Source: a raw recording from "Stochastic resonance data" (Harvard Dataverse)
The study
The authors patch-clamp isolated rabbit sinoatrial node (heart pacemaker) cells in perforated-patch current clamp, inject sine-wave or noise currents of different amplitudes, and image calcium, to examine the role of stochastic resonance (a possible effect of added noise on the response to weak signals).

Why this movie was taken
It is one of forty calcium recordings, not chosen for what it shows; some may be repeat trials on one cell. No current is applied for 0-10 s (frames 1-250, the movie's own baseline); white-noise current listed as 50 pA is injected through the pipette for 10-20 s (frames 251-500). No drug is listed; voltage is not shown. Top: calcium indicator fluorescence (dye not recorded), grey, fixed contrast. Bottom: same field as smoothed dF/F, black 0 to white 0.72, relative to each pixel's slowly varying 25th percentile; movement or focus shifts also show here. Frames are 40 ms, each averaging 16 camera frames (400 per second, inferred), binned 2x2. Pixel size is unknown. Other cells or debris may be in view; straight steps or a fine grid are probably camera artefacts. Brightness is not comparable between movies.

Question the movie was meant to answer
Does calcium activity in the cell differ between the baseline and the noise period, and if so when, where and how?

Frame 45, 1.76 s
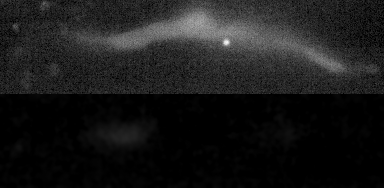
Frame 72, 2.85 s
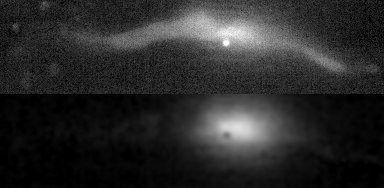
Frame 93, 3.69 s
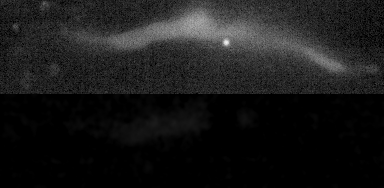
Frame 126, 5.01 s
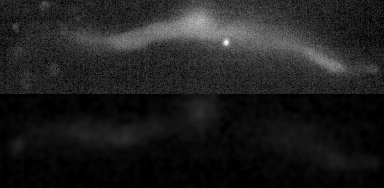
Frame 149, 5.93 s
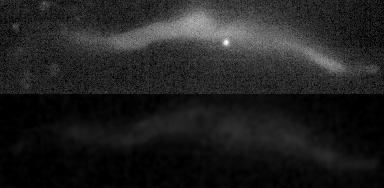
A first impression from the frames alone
Baseline intervals alternate short-long, as if a clock of about 1.3 s skipped every third beat. Seen: the noted baseline peaks (0.92, 2.32, 4.69, 6.05, 8.62, 9.98 s) give intervals of about 1.40, 2.37, 1.36, 2.57 and 1.36 s. The three short ones agree to about one frame. The notes called this simply irregular. In the second long gap the weak cell-wide rise falls near 7.45 s, 1.40 s after the fourth beat, just when a beat would be due. In the first long gap, strong opposite-arm release with a diffuse rise on the other side comes at about 3.53-3.61 s, and the next beat follows about 1.1 s later, close to the 1.17 s that follows the 7.45 s event. Inference: a calcium or membrane oscillator may keep cycling while some cycles fail to reach threshold. That would be a marginal, subthreshold pacemaker, the state in which added noise could plausibly matter. Five intervals may alternate by chance, and the 3.5 s event was picked after seeing the pattern.

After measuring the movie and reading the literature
Slow pacemaker cell shows one faint, failed beat
In one slow heart-pacemaker cell, one of two long pauses between beats holds a faint calcium rise over the whole cell about when a beat was due, but the proposed clock that skips every third beat is not shown, because the other long pause is interrupted by a travelling calcium wave and there are only five intervals.

The deciding tests could not be run: voltage at 2.89 and 7.45 s, and a longer baseline of this cell. A cycling clock is therefore not shown. What I keep is narrower: 1 of 2 long baseline gaps contains a faint cell-wide calcium rise near the time a beat was due.

The full-size beats do come at short and long intervals, 1.36, 2.40, 1.36, 2.53 and 1.40 s. But the long gaps differ. In the first, a calcium wave starts right of centre at 2.81 s and crosses the cell in about 0.12 s; beats take 0.01-0.05 s. It moves the bright dot little (0.4 px against 1.1-1.9 px), so I infer a release wave. The reader left it out. Counted as a beat, it removes the alternation. The later 3.53 s event is two local releases.

In the second gap, at 7.45-7.49 s, the whole cell brightens to about one eighth of a beat. At its peak frame it is as even as a beat (CV 0.14). Against a membrane origin, it begins in patches and takes 0.28 s to rise, where beats take 0.08-0.20 s; and under a second segmentation its CV, 0.23-0.24, only matches the earlier wave. Failed ignition and summed local releases both remain possible.

Five random intervals alternate strictly 20% of the time, and a calcium peak lies within 0.10 s of a random diastolic moment 35% of the time. Multiples of 1.275 s fit with p=0.006, after the pattern was seen. A 0.64 s cycle is not significant.

None of five other movies shows such two-class alternation, though 604 alternates weakly (r=-0.85, eight intervals). 610 and 594 have gaps near twice the short interval, but 610's in-gap event is local, so the faint even rise has no baseline repeat; small even events do appear under noise. 

Processing: 40 ms averaging hides timing below a frame; out-of-focus blur and dF/F smoothing can make local release look even, more so at low amplitude, though I measured from the unsmoothed top panel. Motion and lamp flicker do not explain the rise. A 10 s excerpt could easily produce the alternation by chance.

The source paper, in the parts read, reports subthreshold oscillations in dormant cells and better rhythm of slow cells in noise, not this pattern. Missed ignitions with failed release growth are already described in guinea-pig cells (PMC8063038); long series showed no interval memory (PMC4062511). What is left is one example in one slow rabbit cell: a new case of a known kind.

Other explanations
1. Persisting roughly 1.3 s oscillator that skips cycles. For: post hoc comb fit at 1.275 s (p=0.006), 7.45 s is on time. Against: 2.89 s wave, local 3.53 s event, long gaps 1.76 and 1.84 times the short mean (1.89 and 1.99 only at a refitted 1.275 s), n=5, not repeated elsewhere. About 0.10.

2. Summed local releases: 7.45 s is a chance overlap of local releases plus diffusion and blur, with no failed ignition. For: patchy onset, slow 0.28 s rise, CV tied with the wave in one segmentation, 35% coincidence rate. Against: ends fill too, and every other clear local event stays uneven (CV 0.54 or more). About 0.20.

3. A roughly 0.64 s release cycle with beats on every second or fourth release. For: first release after a beat at 0.60-0.72 s in four of five gaps; noise-period median beat interval 0.66 s. Against: autocorrelation not significant (p 0.11-0.14 block shuffle, 0.21-0.41 circular shift), fifth gap 1.0 s, weak multiples fit. About 0.13.

4. Artefact. Against: dot displacement 0.13 px, under the quiet median 0.22; background rises only 2.6% at 7.49 s (27% at a beat), the same one-tenth ratio as the cell signal, so scattered cell light rather than lamp flicker; no repeated frames, 0.04% of pixels saturated. About 0.02.

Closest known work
Nearest, opened (passages): PMC8063038. Guinea-pig dormant cells under beta-adrenergic/cAMP stimulation show "missed ignitions" at "would-be firing" times, preceded by failed escalation of the local-release ensemble. Same: failed ignition with small calcium release between full beats. Differs: species, drug-induced transition, voltage recorded. Left as new: one example in a slow-firing rabbit cell with no drug listed, without voltage.

PMC3695077 (passages opened): rabbit cells; timing and synchrony of local releases contribute to cycle length variation. No skipped cycles in the passages read.

PMC4062511 (passages opened): guinea-pig cells, 158-beat runs, no interval autocorrelation at lags 1-20, normal distributions; says this agrees with earlier rabbit findings. Against regular alternation as a general feature, but its cells beat regularly.

PMC13174630 (opened): source paper, as above.

PMC6402562 (Kim 2018, dormant and dysrhythmic cells): tried, not in the open collection; it could already describe this.

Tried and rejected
A 0.64 s release clock: suggestive, not significant. The 3.53 s event as a skipped beat: rejected, local and after a wave. 7.45 s as the uniquely even event: withdrawn after a second segmentation. 610's missed beat as the same cell-wide failed rise: withdrawn, it is local. Two-class alternation elsewhere: not found; 604 shows lag-1 r=-0.85 over eight intervals and one ordered run of five with long/short 1.15, a weak beat-to-beat alternation that counts partly for the reader's idea. Motion, lamp or focus artefact: not supported. Movie 590 was analysed with a mask that includes bright debris, so its spatial evenness values (CV 0.6-0.8, even at beats) are uninformative; 594's beats also score high (median CV 1.1), so evenness there is a poor test. Searches for skipped beats and integer-multiple intervals gave no direct match among titles and openings.

